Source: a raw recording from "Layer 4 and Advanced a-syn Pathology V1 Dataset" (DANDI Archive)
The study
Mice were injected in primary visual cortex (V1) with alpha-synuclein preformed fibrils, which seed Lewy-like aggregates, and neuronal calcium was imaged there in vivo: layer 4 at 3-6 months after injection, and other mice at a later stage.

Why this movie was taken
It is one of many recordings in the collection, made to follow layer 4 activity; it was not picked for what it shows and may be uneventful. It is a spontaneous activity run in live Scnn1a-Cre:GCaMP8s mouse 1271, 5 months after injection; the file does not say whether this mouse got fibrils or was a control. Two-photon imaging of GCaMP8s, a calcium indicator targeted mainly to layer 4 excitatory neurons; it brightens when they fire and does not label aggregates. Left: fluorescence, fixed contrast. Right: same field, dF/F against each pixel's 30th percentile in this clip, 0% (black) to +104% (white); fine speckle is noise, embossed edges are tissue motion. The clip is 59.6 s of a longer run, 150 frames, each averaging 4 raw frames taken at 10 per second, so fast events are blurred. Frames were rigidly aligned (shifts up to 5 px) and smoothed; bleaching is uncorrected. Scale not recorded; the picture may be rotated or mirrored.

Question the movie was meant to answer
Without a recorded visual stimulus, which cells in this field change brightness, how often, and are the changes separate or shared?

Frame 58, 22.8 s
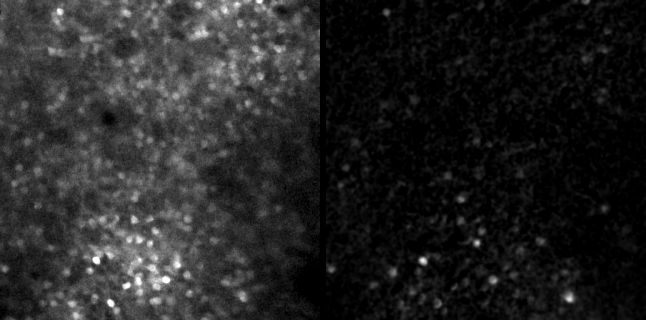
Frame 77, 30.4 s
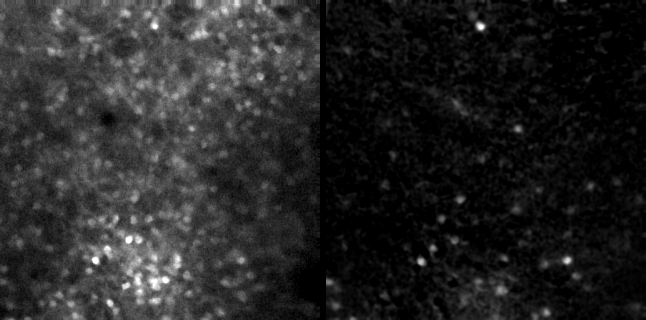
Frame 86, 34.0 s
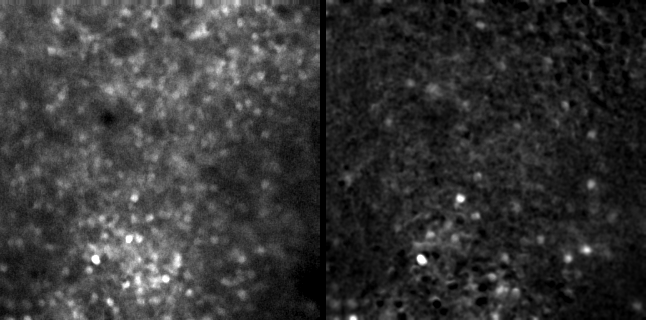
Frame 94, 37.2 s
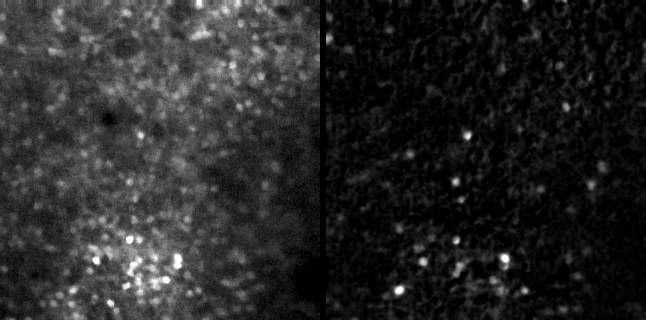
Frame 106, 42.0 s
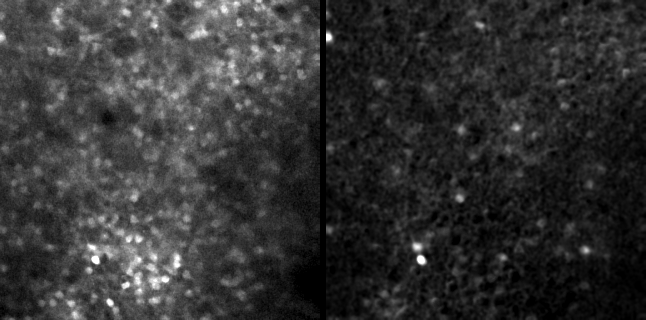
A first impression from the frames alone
A single-minute, near-continuous activation of one soma starting abruptly at about 19 s. Seen: the soma is quiet for about 18 s, then elevated almost to the end, with partial dips near 36.8, 46.8 and 50.5 s. Because it is active for about two thirds of the clip, its 30th-percentile baseline sits close to the upper edge of its quiet level, so dF/F may understate it. Established: stressed or hyperactive neurons can show prolonged calcium, and this is reported near some pathologies, but treatment is unknown here. The dips show that its calcium can fall, which argues against a dying, calcium-overloaded cell. Inference: strong sustained drive or high excitability.

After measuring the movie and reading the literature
One neuron stayed on for 41 seconds
In a one-minute recording from mouse visual cortex, one nerve cell was fairly quiet for 18 seconds and then stayed bright, with small dips, until the clip ended, while a clip from another run shows what looks like the same cell staying quiet.

One cell of 267 detected regions in this clip turned on and stayed on. It cannot be tested here why, or whether it later turned off: treatment, behaviour, spikes, run order and the rest of the run are missing.

What is seen is solid. A faintly visible soma, nearly quiet for 18 s, brightens over about 1.6 s from frame 46 and never again falls below 56% above its quiet level. Clipping makes the plateau look smoother than it is: there are about nine partial dips, not three, and the second half is brighter. The reader's baseline warning is correct. Across onset, none of 44 neighbouring regions steps like this cell (at most +29%, against +88%), and alignment shows no step. There is slight slow image change over the clip.

Averaging four raw frames merges spikes, and the excerpt cuts the bout, but neither can produce the step.

Among 1,413 regions in six clips it has the longest uninterrupted run, 41 s. The next are 27 s at a +30% threshold and 22 s at +50%; near its display ceiling the lead shrinks to 19 against 16 s, and by fraction of time active it is second. One cell in another mouse reaches 40.8 s if short dips are bridged. So it is an outlier at the end of a tail. But 64 of 337 active regions are on at a clip edge, so others may be cut short.

The most useful test is rec_16239115, same mouse and age, whose field overlaps by registration. The matched cell is quiet for a full minute. This narrows less than it first seems. Of six matched regions active over 20% of frames here, it is the only one wholly quiet there; at over 10%, four of 16 are. Its resting contrast is also lower there, so it may sit partly out of plane. The clip therefore suggests, and does not prove, that the bright state is not permanent. It argues against a dying cell only if that run is later.

The best reading is a bout of strong firing (about 70%). That the signal means repeated firing or sustained calcium entry is inference from the indicator's fast decay. Drive and excitability cannot be separated, and coupling to the field is barely above chance.

The nearest opened paper, PMC8376248, finds only about 42% of visual cortex neurons active again five minutes later. Hyperactivity after fibril seeding is a group result elsewhere (PMC8643497). What is left as new is one long bout in one layer 4 cell. The record reports none, and no source paper was found. Interest is low.

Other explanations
1. Pathological hyperactivity (fibril effect), about 15%. For: outlier duration; hyperactivity in a related model (PMC8643497). Against: one cell, quiet in the overlapping clip, shorter long runs in another mouse of equally unknown treatment. Untestable here without treatment labels.
2. Calcium overload or a dying cell, about 5%. Against: partial dips and stable outline. The quiet state in rec_16239115 counts against it only if that run is later; order unknown. Nuclear filling could not be judged (soma about 8 px wide, clipped after onset; in frames 46-47 the rise is a filled, uneven patch with no clear ring).
3. Axial drift bringing a bright soma into plane, about 4%. For: slight slow image change and lower contrast in the other run. Against: 0 of 44 neighbours step like it and the template does not step.
4. Non-neuronal or contaminating process, about 5%. Size and shape match neighbouring somata; indicator is Cre-targeted.
5. Display or neuropil artefact, about 1%. Clipping flattens the plateau but cannot create the step.

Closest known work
Nearest, passages read: PMC8376248, awake mice with no fibril treatment mentioned in those passages, layer 2/3 visual cortex. Only about 42% of neurons active in one spontaneous session were active in the next, 5 minutes later; neurons were active about 15.5% of frames. Same: a cell on in one run and quiet in another. Differs: layer, indicator, no bout lengths in passages read. What is left as new: one uninterrupted 41 s bout in one layer 4 cell, a description only.
PMC8643497 (passages read): fibril-seeded mice, somatosensory cortex; raised transient frequency and amplitude, kinetics unchanged. Differs: group statistics, striatal injection, no tens-of-seconds bouts in passages read.
PMC8651654 (passages read): amyloid mice; highly active neurons more common and more persistent over weeks, also present in wild type. Differs: disease model, event rate rather than duration.
PMC13247236 (passages read): rare large 'plateau-like' calcium events in hippocampus. Differs: region and task.
PMC11507930 (passages read): loss of inclusion-bearing cortical neurons, structural imaging; no single-cell calcium activity in passages read.

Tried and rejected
Motion or focus step at onset: none matching. Duplicated frames: none. Field-wide event at onset: 11 cells stepped up by more than 0.15, exactly the clip median. Registering the 6-month movie: failed; the positive control (0.99) came from the same clip, so it does not show a month-old match would be found. Resting-contrast ratio for this cell in a check: unusable, because that region centre lies towards the dark hole and both values are negative; a check is used instead.
Averaging and excerpting: averaging 4 raw frames (0.4 s) merges separate spikes and can make fast firing look continuous, but cannot make a 41 s step. Smoothing and rigid alignment cannot either. The 59.6 s excerpt cuts the bout and others: 64 of 337 active regions are on at a clip edge, so the ranking is uncertain. Cells on throughout a clip are invisible to a within-clip baseline. Display clipping makes peak values lower bounds.

